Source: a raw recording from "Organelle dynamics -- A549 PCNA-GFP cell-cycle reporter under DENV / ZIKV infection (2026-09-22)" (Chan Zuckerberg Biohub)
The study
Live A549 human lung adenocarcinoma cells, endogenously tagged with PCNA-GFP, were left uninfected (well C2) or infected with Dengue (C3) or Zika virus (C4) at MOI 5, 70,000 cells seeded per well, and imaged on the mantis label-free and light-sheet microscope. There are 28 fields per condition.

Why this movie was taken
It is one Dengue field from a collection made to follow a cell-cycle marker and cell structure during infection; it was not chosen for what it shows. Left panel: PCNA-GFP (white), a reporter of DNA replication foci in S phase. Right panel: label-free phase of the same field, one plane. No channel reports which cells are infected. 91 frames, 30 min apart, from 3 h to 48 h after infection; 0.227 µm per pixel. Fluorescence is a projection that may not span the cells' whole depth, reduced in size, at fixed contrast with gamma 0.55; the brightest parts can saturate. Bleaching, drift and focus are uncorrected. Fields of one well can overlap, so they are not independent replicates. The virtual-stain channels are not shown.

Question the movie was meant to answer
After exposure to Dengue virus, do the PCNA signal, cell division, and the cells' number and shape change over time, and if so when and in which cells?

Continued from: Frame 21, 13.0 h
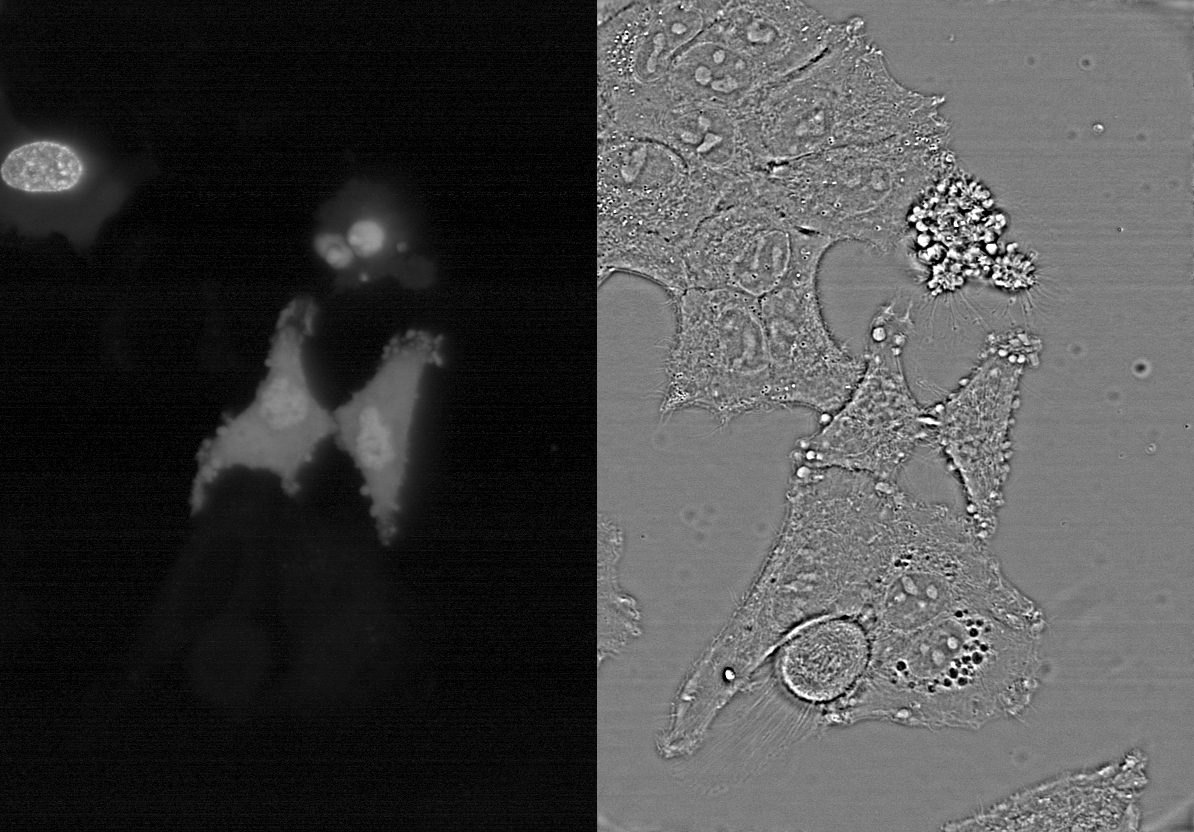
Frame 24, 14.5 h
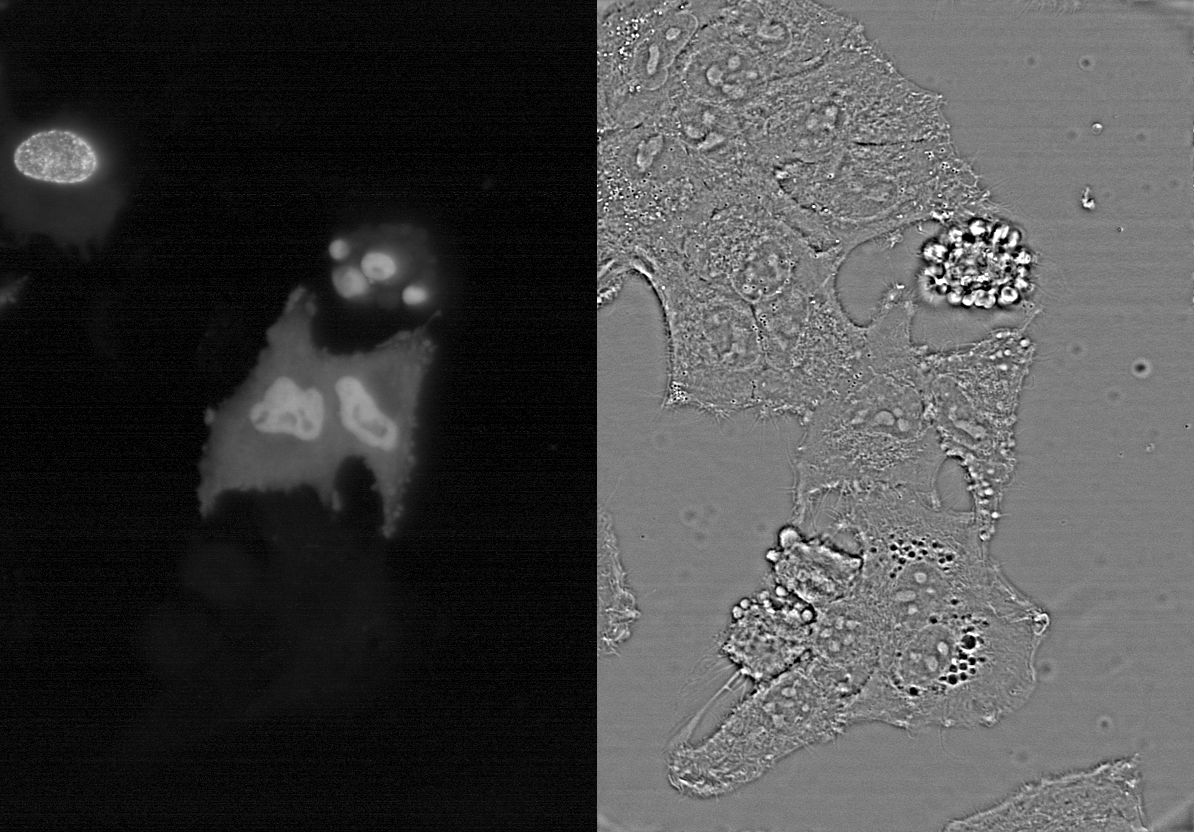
The two tagged daughters settle into G1. Their nuclear PCNA rises above the cytoplasm by 13.5 h and stays smooth, dark nucleoli sharpen, and no replication foci appear, as expected when import resumes through rebuilt envelopes and nucleoli re-form. One nucleus is lobed, perhaps from uneven reassembly. Both cells spread side by side, though the junction no longer shows whether abscission is complete.

The weakly tagged sphere has divided as well. Its nuclear outline and nucleoli were lost before it rounded; it flattens by 13.5 h, and by 14–14.5 h two nuclei with clear nucleoli lie where there had been one. Furrowing fell between frames, so rounding, division and respreading took about an hour. Its elongated neighbour then retracts at 14 h, leaving fibres, and by 14.5 h forms two similar-sized blebbing masses. This is probably cytokinesis, but no plate was seen and apoptotic fragmentation remains possible; respreading would decide it.

The dying cell's apoptosis advances: its PCNA-containing bodies separate and its blebs become larger and rounder. The upper cell keeps a bright rim with granular foci, so it remains in S phase.

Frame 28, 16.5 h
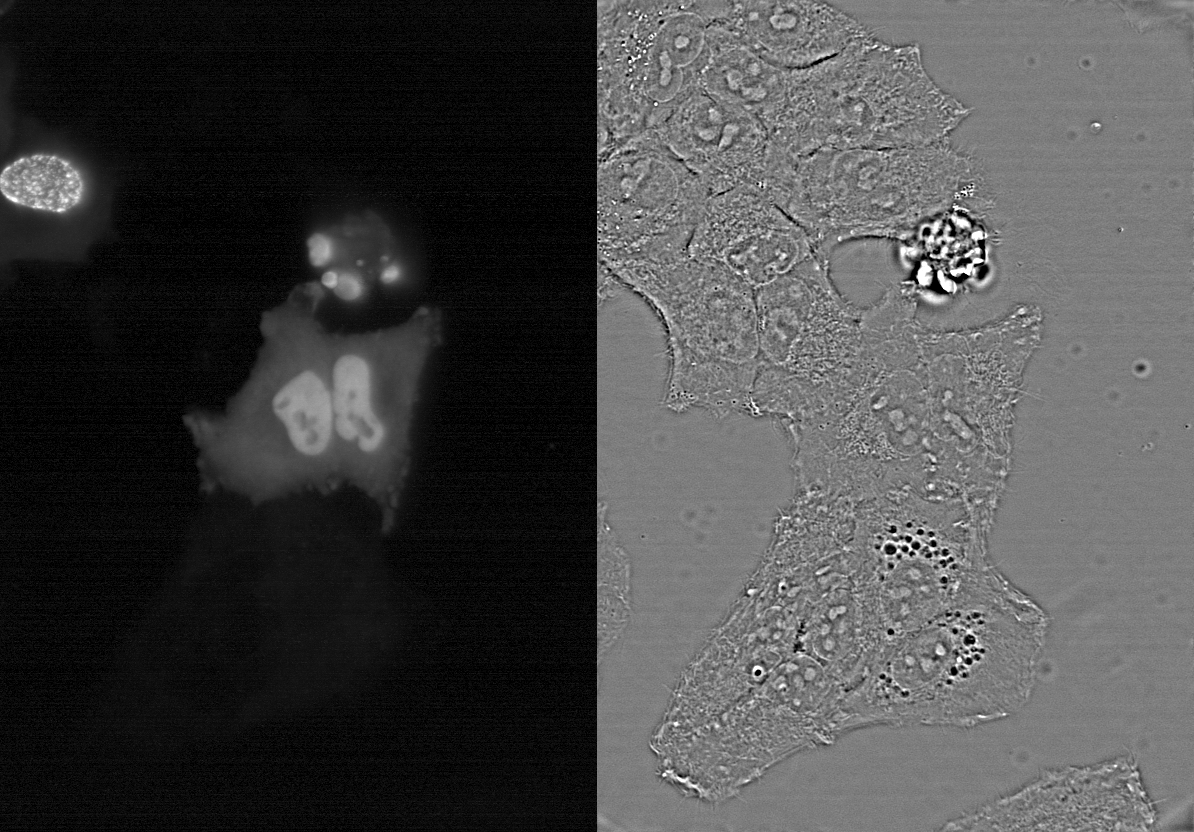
The two blebbing masses in the lower group were daughters finishing cytokinesis, not apoptotic fragments. Within 30 min they re-adhere and flatten beside their neighbours, and they stay spread with nuclei and nucleoli visible through 16.5 h. With the division just before it, this leaves four young daughters beside the two cells with perinuclear bodies, so cycling in this group is brisk after Dengue exposure.

The upper cell is moving from mid toward late S phase. Its PCNA still outlines the nuclear rim, but by 16–16.5 h the interior resolves into fewer, brighter and coarser foci. Replication has now lasted over 12 h without stalling, which is ordinary for this line: seven cells followed from S entry to exit in the uninfected well took 14–17 h.

The tagged daughters remain in G1, with smooth nuclear PCNA. Their nuclei enlarge and come to lie side by side, one smoothing while the other gains a notch, probably as the envelopes and cytoskeleton reorganise. A faint seam between the cells at 16 h favours two cells over one binucleate cell.

The apoptotic cell compacts, and its nuclear bodies rearrange but still hold PCNA, suggesting their membranes are not yet freely leaking. The corner cell's perinuclear bodies enlarge modestly, mainly beside its upper nucleus.

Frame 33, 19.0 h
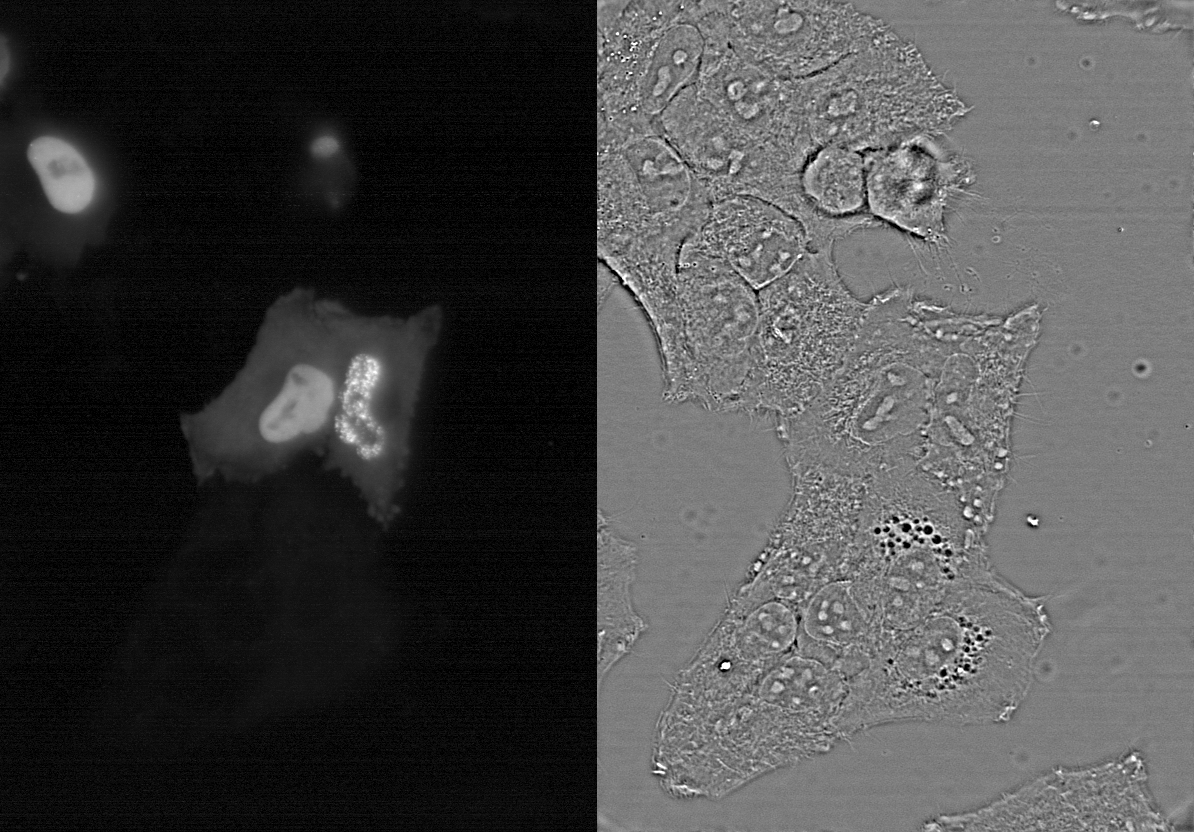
The upper cell finishes replicating and enters G2. Its PCNA foci coarsen by 17.5 h, thin out through 18.5 h as the diffuse pool rises, and are gone by 19 h, leaving smooth signal around a dark nucleolus. Its S phase lasted about 15 h, within the 14–17 h of cells followed in the uninfected well, so nothing here shows that Dengue exposure slowed it.

One tagged daughter now begins S phase. Its notched nucleus turns granular at 18 h and fills with bright foci by 18.5–19 h, only about 5 h after re-forming, so G1 was short. Its sister stays smooth, presumably still in G1. That asynchrony favours separate cells, since nuclei sharing cytoplasm usually start replicating together.

Next to the apoptotic cell, a weakly tagged neighbour rounds into a sphere with retraction fibres at 18.5 h, and two rounded bodies occupy its place at 19 h, probably daughters in cytokinesis. Dim PCNA remnants overlie the outer body, so it might instead be, or carry, the apoptotic debris, which has lost its adhesion and shifted. Respreading would decide this.

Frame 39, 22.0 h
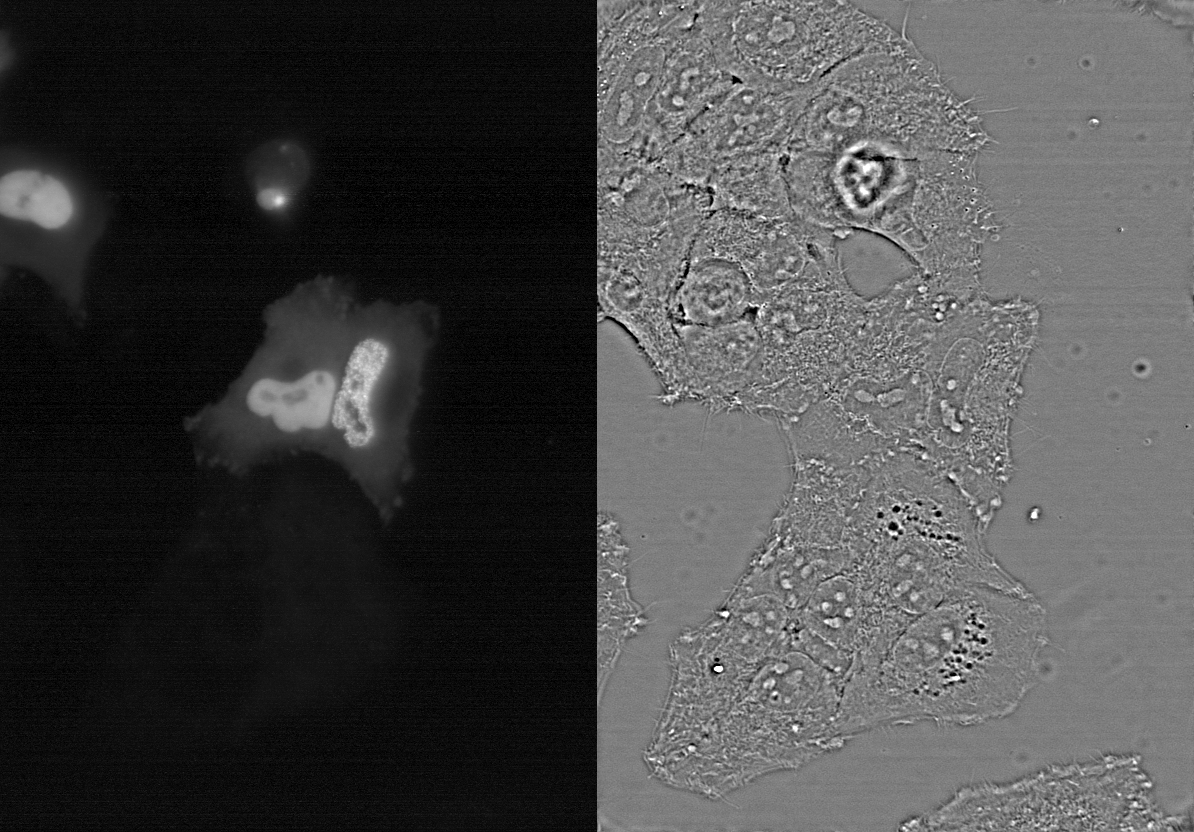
The weakly tagged cells keep dividing. In the upper cluster one cell loses its nucleoli by 20 h and is round at 20.5 h with two separated bands of condensed material, probably anaphase chromosomes; by 21.5–22 h two nuclei lie in its place. Lower in the cluster, a central cell swells and rounds by 21 h, forms two rounded bodies by 21.5 h, and one is already flattening at 22 h, so this too is probably cytokinesis, though no plate is seen.

The pair beside the dead cell respreads by 20 h, and a nucleus appears on each side by 20.5 h despite the overlying debris, so that was a division. The apoptotic remnant compacts into a sphere above the spread cells, and its PCNA concentrates into one bright spot, probably condensed nuclear material. Neighbouring cells spread into the space it left, enclosing a small gap.

The replicating daughter stays in S phase, its foci becoming finer and more densely distributed, consistent with early to mid S. Its sister folds into a lobed nucleus but keeps smooth PCNA, probably still in G1. The upper cell stays smooth and unrounded in G2, about 3 h after replication ended, as it migrates away.

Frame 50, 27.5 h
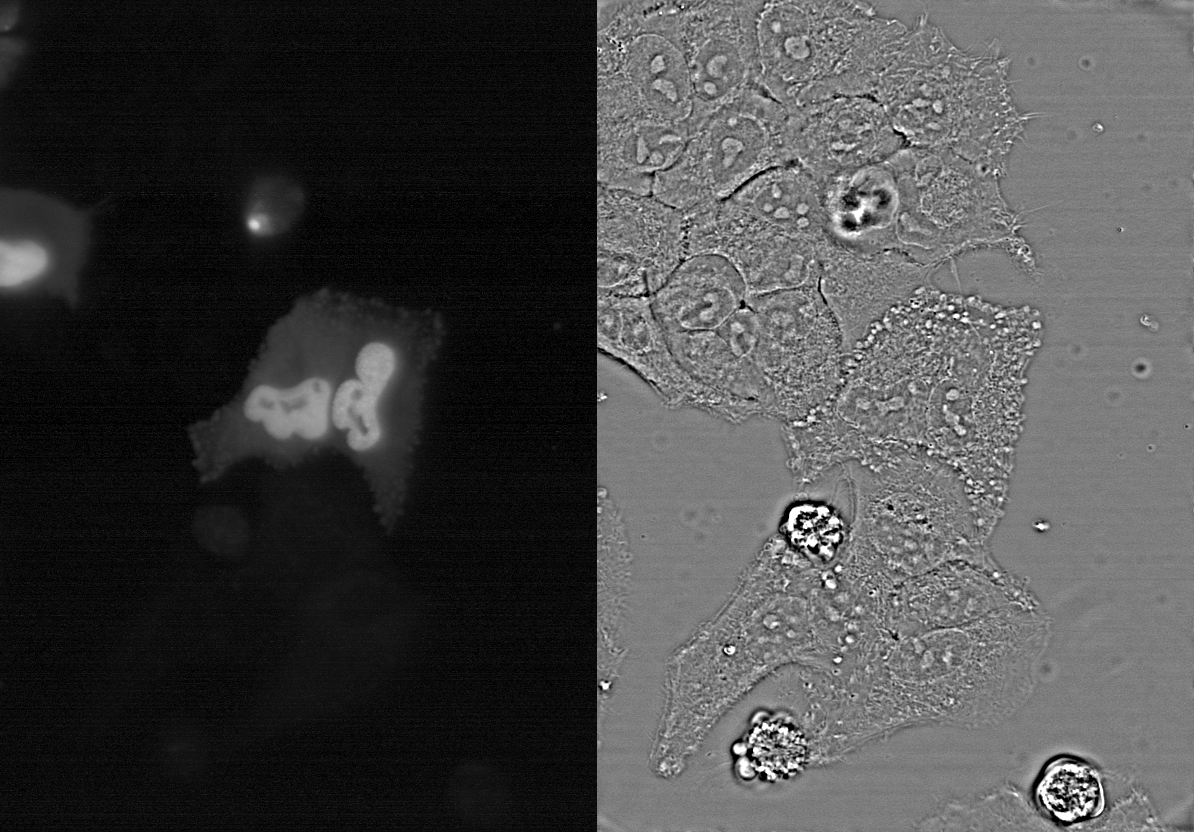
Cell death now runs alongside continuing division. Three weakly tagged cells collapse into blebbing masses: one in the separate cell below begins blebbing by 24 h, and two in the lower group follow at 25.5 and 26.5 h. By 27.5 h all three are compact, knobbly and not respreading, so apoptosis is likely. The two in the lower group lie where daughters of the 13–15 h divisions lay, one from each pair, so both probably died only 11–13 h after birth. The timing would fit virus-induced death, but without an infection marker this is only a guess.

The upper cell with perinuclear bodies shows rounded paired bodies at 25.5 h and respreads as two cells by 26–26.5 h. An upper-cluster cell rounds at 26 h and is two by 26.5 h, so division persists. The perinuclear bodies fade by 24 h, perhaps as droplets are consumed or vacuoles shrink.

The replicating daughter's foci lose almost half their contrast between 23.5 and 24 h, leaving a faint grain that its sister lacks. S phase thus showed clear foci for only 6 h and no late pattern, against 14–17 h in uninfected cells, so replication probably halted early. Both sisters' nuclei are now lobed and their margins fill with blebs, suggesting stress. The upper tagged cell remains in G2 over 8 h, whereas uninfected cells reached mitosis 1.5–4 h after S phase.

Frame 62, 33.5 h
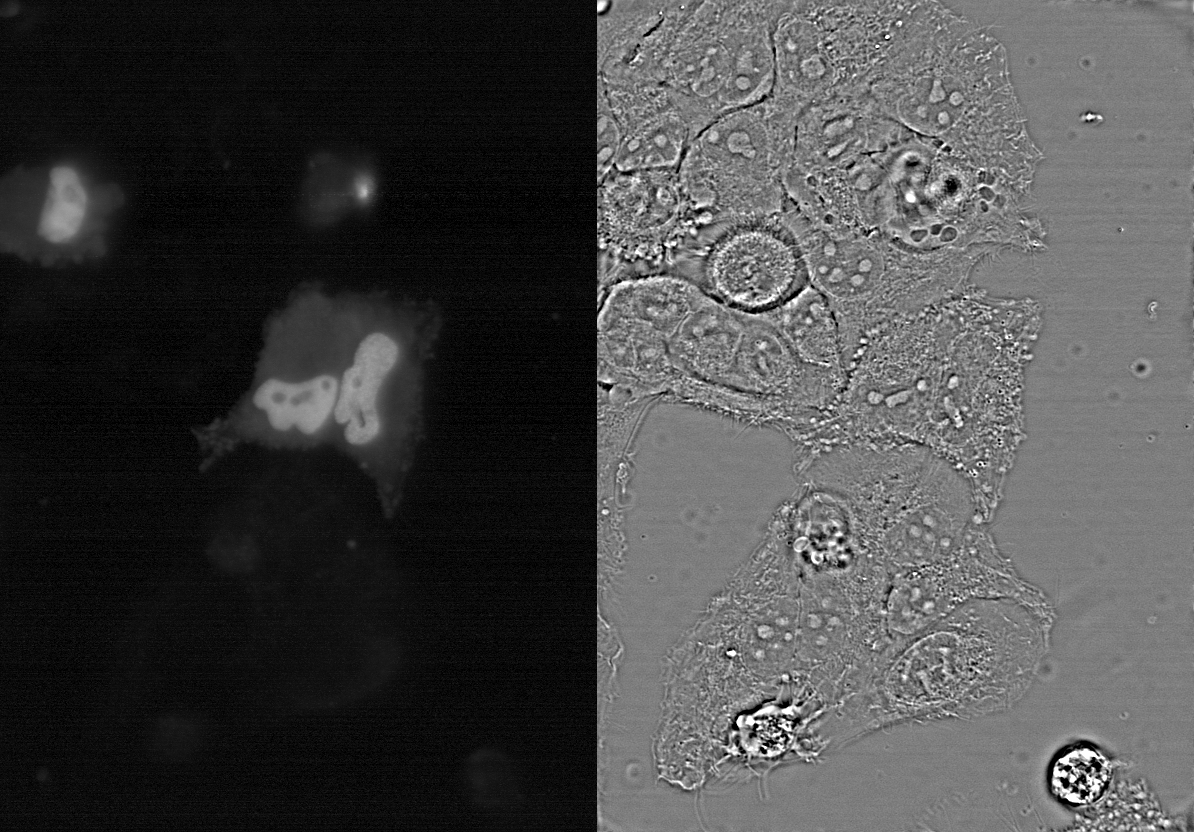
The weakly tagged cells keep dividing, while neighbours appear to be clearing the dead ones. In the upper cluster, a cell rounds at 28.5 h and two small cells occupy its place by 29–29.5 h, probably daughters. At the cluster's outer side another cell loses its nucleoli at 28.5 h and rounds with retraction fibres at 29 h; it has flattened by 29.5 h and an extra small nucleus lies there by 30–31 h, so it probably divided too. A third is a smooth sphere at 33.5 h, consistent with mitosis, though its outcome is not yet seen.

The upper apoptotic body in the lower group loses its sharp refractility from about 29.5 h and comes to lie within a rounded outline, suggesting engulfment by a neighbour. The older remnant loosens beside new vacuoles, and its PCNA spot shifts and fades by 33.5 h, consistent with breakdown, although focus could contribute.

The upper tagged cell has not divided more than 14 h after S phase. At 28.5 h a honeycomb of clear vacuoles or fluid gaps surrounds its drawn-in centre, mostly gone by 30.5 h. By 33.5 h its body contracts into lobes around an angular nucleus, suggesting G2 arrest with stress or early apoptosis, but infection is unproven. The tagged sisters survive with lobed nuclei; one keeps an unchanging faint grain without distinct foci, which is not a new S phase, and the other stays smooth.

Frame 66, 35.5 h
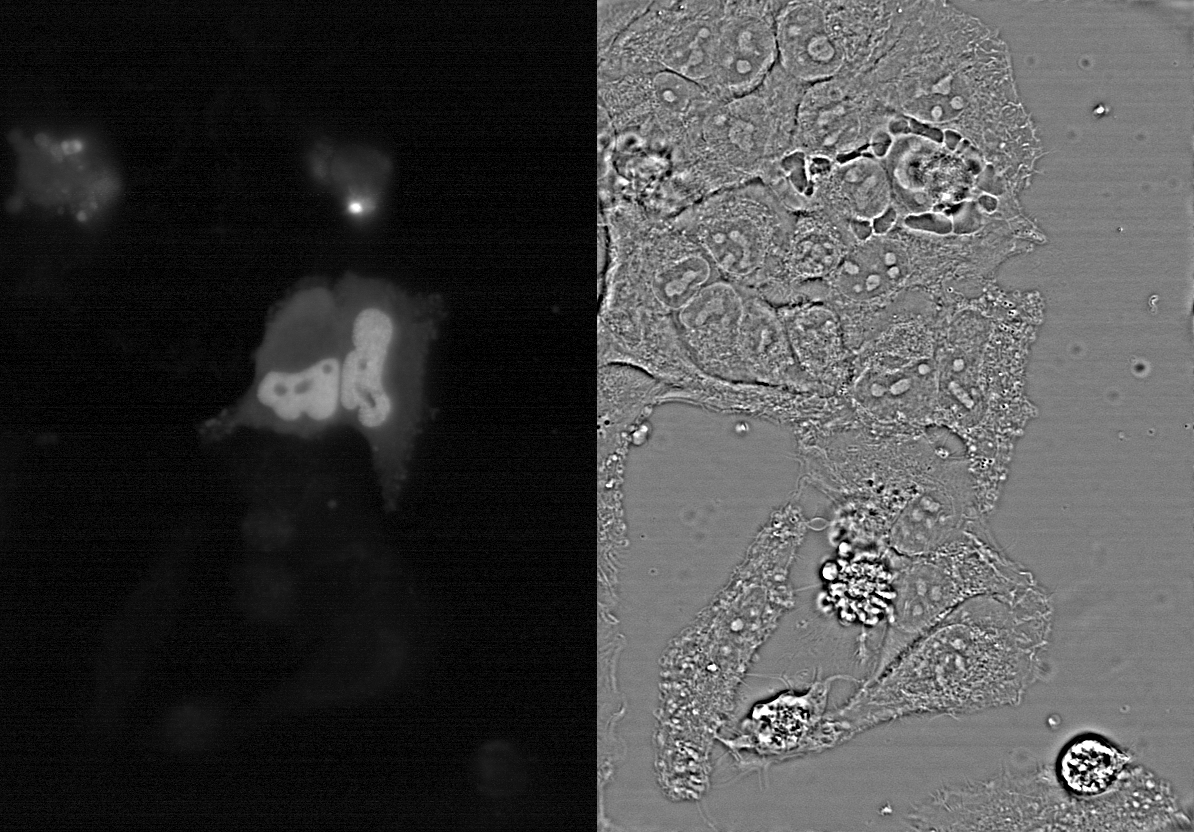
The upper tagged cell dies without dividing, about 15 h after replication ended, so its long G2 ends in probable apoptosis. Between 33.5 and 34 h its nuclear PCNA spills through a knobbly, blebbing body and the recorded signal falls to about a third, so much of the protein has leaked or left the imaged depth; the rest persists dimly with brighter small bodies to 35.5 h. Blebbing and fragmentation argue against mitosis, but Dengue's role is unproven.

Division continues beside it: the smooth sphere becomes oval by 34 h and is replaced by two flattening cells by 34.5–35 h, probably daughters. In the lower group, a weakly tagged cell collapses between 34.5 and 35 h into large blebs, then compacts, probably by apoptosis. It is probably the third of the four daughters born there at 13–15 h to die; the last survivor narrows into a strip, opening a gap.

The older remnant stays within a rounded outline as surrounding vacuoles or intercellular spaces enlarge. Its PCNA spot brightens again and shifts, so the earlier fading was not clear evidence of breakdown. One tagged sister keeps its faint, unchanging grain, so it shows no active S phase; the other remains smooth.

